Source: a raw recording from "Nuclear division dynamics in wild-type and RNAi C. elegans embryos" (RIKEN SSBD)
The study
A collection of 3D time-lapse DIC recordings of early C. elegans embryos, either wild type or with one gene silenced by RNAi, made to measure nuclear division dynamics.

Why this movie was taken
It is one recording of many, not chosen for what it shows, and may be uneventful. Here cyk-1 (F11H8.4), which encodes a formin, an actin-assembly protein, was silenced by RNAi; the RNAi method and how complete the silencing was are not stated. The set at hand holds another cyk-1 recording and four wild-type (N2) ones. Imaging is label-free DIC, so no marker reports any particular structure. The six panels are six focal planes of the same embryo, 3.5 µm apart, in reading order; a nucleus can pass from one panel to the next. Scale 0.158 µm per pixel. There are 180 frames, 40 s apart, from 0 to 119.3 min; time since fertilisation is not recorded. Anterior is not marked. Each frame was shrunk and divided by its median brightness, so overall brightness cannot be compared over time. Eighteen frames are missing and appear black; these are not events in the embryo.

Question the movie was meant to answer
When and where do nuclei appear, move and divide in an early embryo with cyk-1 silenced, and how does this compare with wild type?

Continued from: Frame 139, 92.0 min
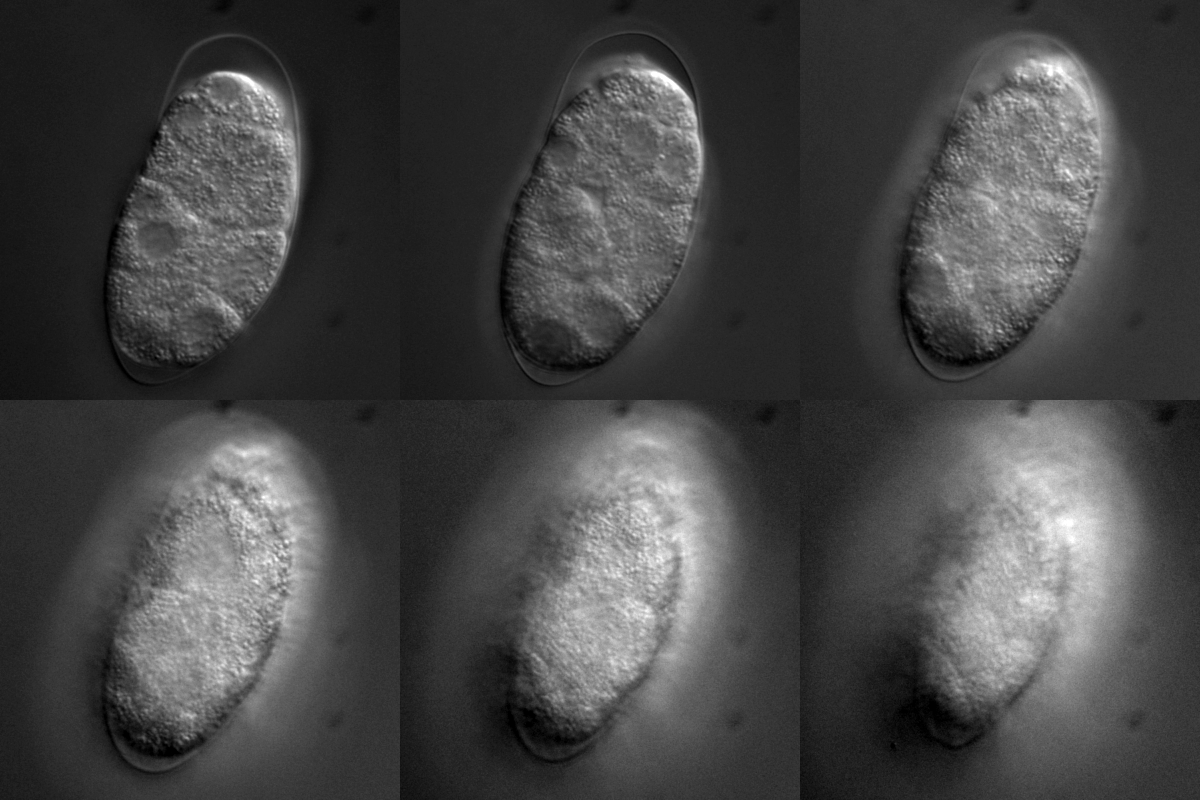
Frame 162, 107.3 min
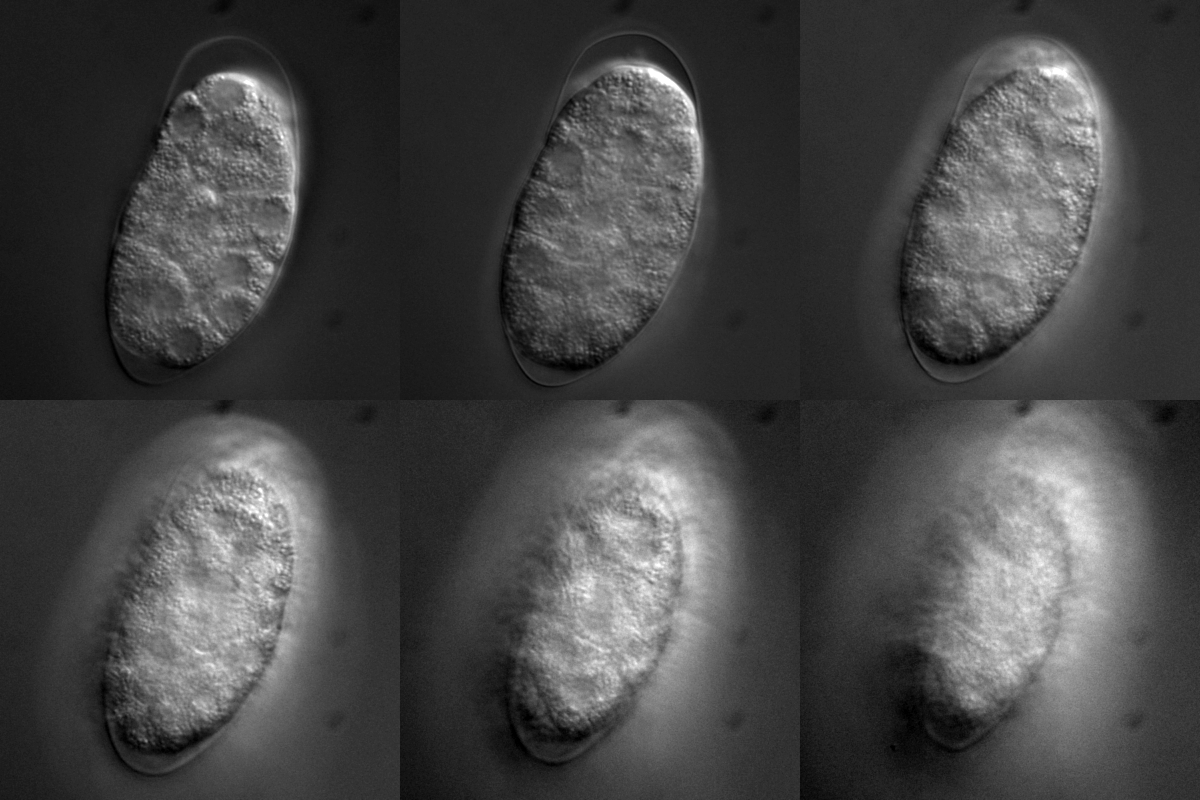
The lagging posterior now appears to go through its own mitosis, so nuclear multiplication continues with cyk-1 silenced. Of the two large posterior discs distinct at 92 min, one is gone by 93.3 min and the other blurs by 94.6 to 95.3 and is gone by 96.6 min, probably through envelope breakdown some 8 to 10 min after the anterior. The mid-flank nucleus follows: it stays sharp to about 96.6 min and gives way to a broad round clearing in the next plane by 98 min, so it too divides late. A deeper posterior disc stays intact from 94.6 to at least 98.6 min, and a smaller one appears beside it by 97.3 min; two minutes is too short for it to have divided, so the newcomer probably moved into focus. By 107.3 min at least three smooth posterior discs are clear, including one at the tip, so envelopes have probably re-formed.

Probably ten or more nuclei now lie across the planes, many smaller than earlier ones. A cleft between two anterior-tip discs, probably sisters, deepens by 100 min, then shallows. Posterior edges separate neighbouring nuclei from about 102.6 to 107.3 min, which suggests continued local furrowing, though complete cells cannot be confirmed.

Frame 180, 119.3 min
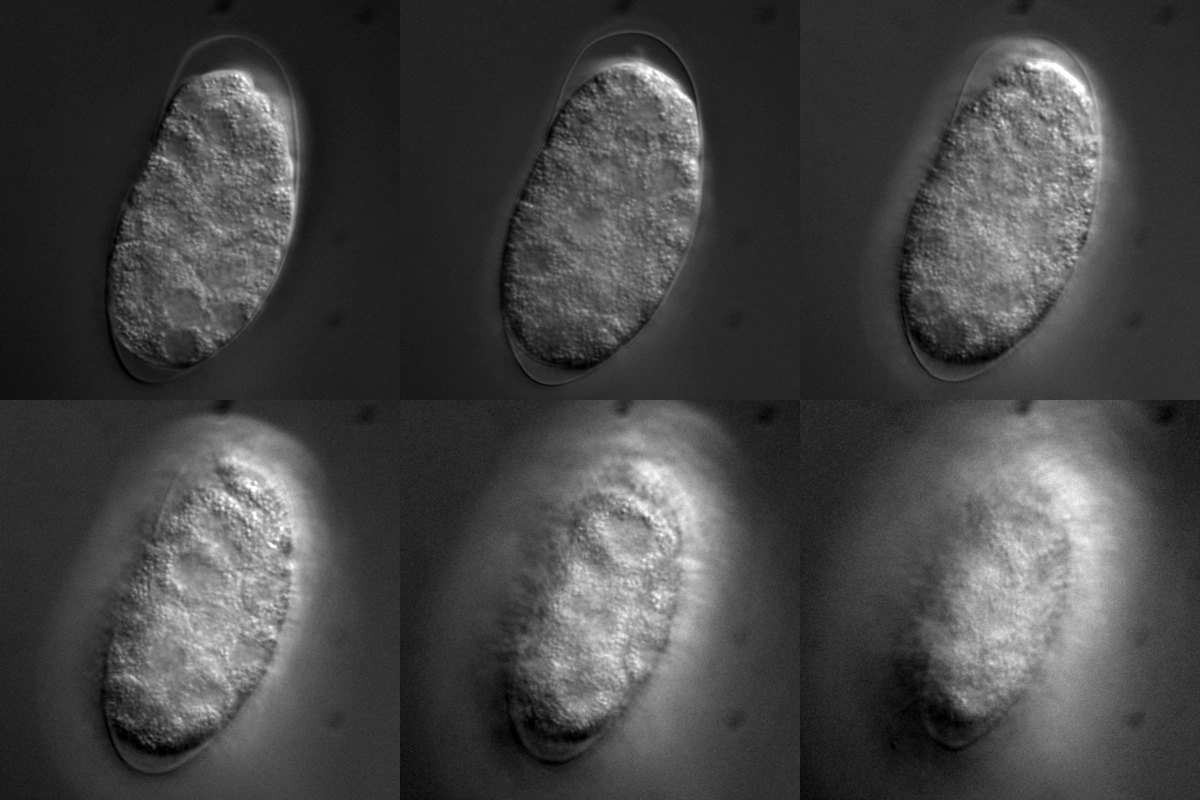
The embryo probably begins another round of mitosis in its shallow anterior and middle regions, with nuclear cycling still uncoupled from stable cleavage. Discs and the membrane edges between them stay fairly distinct through 113 to 115 min. By 117.3 to 119.3 min the anterior-tip and mid-flank discs give way to irregular clearings, as expected of envelope breakdown, though movement out of focus could contribute. Entry this late, some 30 min or more after the fifth round, suggests that the cycle is lengthening.

The posterior nuclei also blur, but a broad disc persists near the tip, so timing there is unclear. Deep in the anterior, a large oval clearing ringed by granules sharpens by 119.3 min; it could be a swollen nucleus or a mitotic clearing.

Transverse and posterior boundaries fade in the shallow plane and the anterior-tip cleft flattens, through retraction or tilting. At the end, the cyk-1-silenced embryo holds many nuclei behind shifting partitions, whereas wild type would have roughly two dozen or more separate cells; complete sealing is never established.

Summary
In this embryo the nuclear cycle keeps running while cyk-1-silenced cortex fails to cleave reliably. CYK-1 normally builds the unbranched actin of the contractile ring. Pronuclei appear by 2 min and meet by 12 min, and their outlines vanish by about 15 min. The spindle evokes a furrow at 18.7 min, but it regresses by 26.7 min, leaving two nuclei that come together in one cell. Both lose their outlines by 32 min, and the second mitosis yields four nuclear sites by 40.7 min amid stronger furrows; from 42 to 44 min the two mid-embryo nuclei look paired. Third and fourth mitoses begin near 47 and 65 min, with the posterior entering last. A probable fifth begins anteriorly near 84 to 86 min and posteriorly near 93 to 96 min; another may begin by 115 to 119 min. Early partitions form, shift and fade, whereas some later ones hold for many minutes, such as the posterior boundary from 58 to 71 min, so contractility persists, through residual CYK-1 or other actin assembly. Sealed cells are never established. Probably ten or more nuclei share the embryo by 107 min.

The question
The movie answers it partly. Nuclear appearance, pronuclear migration and the first two divisions are fairly clear (2 to 40.7 min): one pronuclear pair gives two nuclei, then four nuclear sites, placed anteriorly, posteriorly and near each mid-cell flank. Timing of the third and fourth rounds is readable region by region (47 to 77 min). Later counts and lineages are unreliable, because nuclei change planes, frames are missing and DIC shows no chromosomes. In three N2 recordings examined, the first furrow closes within a few minutes and its membrane lasts, AB nuclei break down before P1 nuclei, and four-cell nuclei are single discs. Here the first cytokinesis fails (18.7 to 26.7 min), sister nuclei converge (24.7 to 28.7 min), both break down by 32 min, and paired nuclei follow (42 to 47 min). First to second envelope breakdown takes about 17 min, against 13 to 14 min in those N2 embryos, but temperature is not stated. In the other cyk-1 recording the first furrow closes slowly into a complete-looking partition, the anterior nucleus still leads, and the interval is also 16 to 17 min. Failure of the first division is therefore not uniform, probably because silencing varies.

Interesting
1. The posterior lags by a few minutes in the third mitosis, about 4 min in the fourth and some 8 to 10 min in the fifth. Polarised cell-cycle regulators may persist despite failed first cytokinesis, or partial partitions may isolate cytoplasm; in wild type P1 trails AB by about 2 min, partly through unequal PLK-1 and cyclin B3 and partly through delayed replication in P1 (PMC7859328). The lag is fairly sure, its cause unsure. PAR and PLK-1 reporters, with par RNAi, would test this.

2. Furrowing is stronger after the second mitosis than the first (34 to 36.7 versus 18.7 to 22 min). More asters may give stronger signals, or formin demand may differ: at the four-cell stage EMS and P2 can divide with little CYK-1 activity while ABa and ABp cannot (PMC6054530). I am confident of the contrast in this embryo, but the other cyk-1 embryo furrowed well at the first division, so it is not general. Myosin and RhoA reporters, with graded depletion or a cyk-1 null, would help; a membrane marker would show which partitions seal.

3. The two nuclei converge after furrow regression, from about 12 µm apart to abutting (24.7 to 28.7 min), and their shared mitosis is followed by paired mid-embryo nuclei. Centrosomal microtubules and dynein could join them, or relaxing cytoplasm could carry them; four centrosomes then sharing two nuclei could send two chromosome sets to one pole. The movement and the septa are clear, the mechanisms guesses. Centrosome and histone imaging, with acute dynein inhibition or microtubule depolymerisation after anaphase, would separate these.

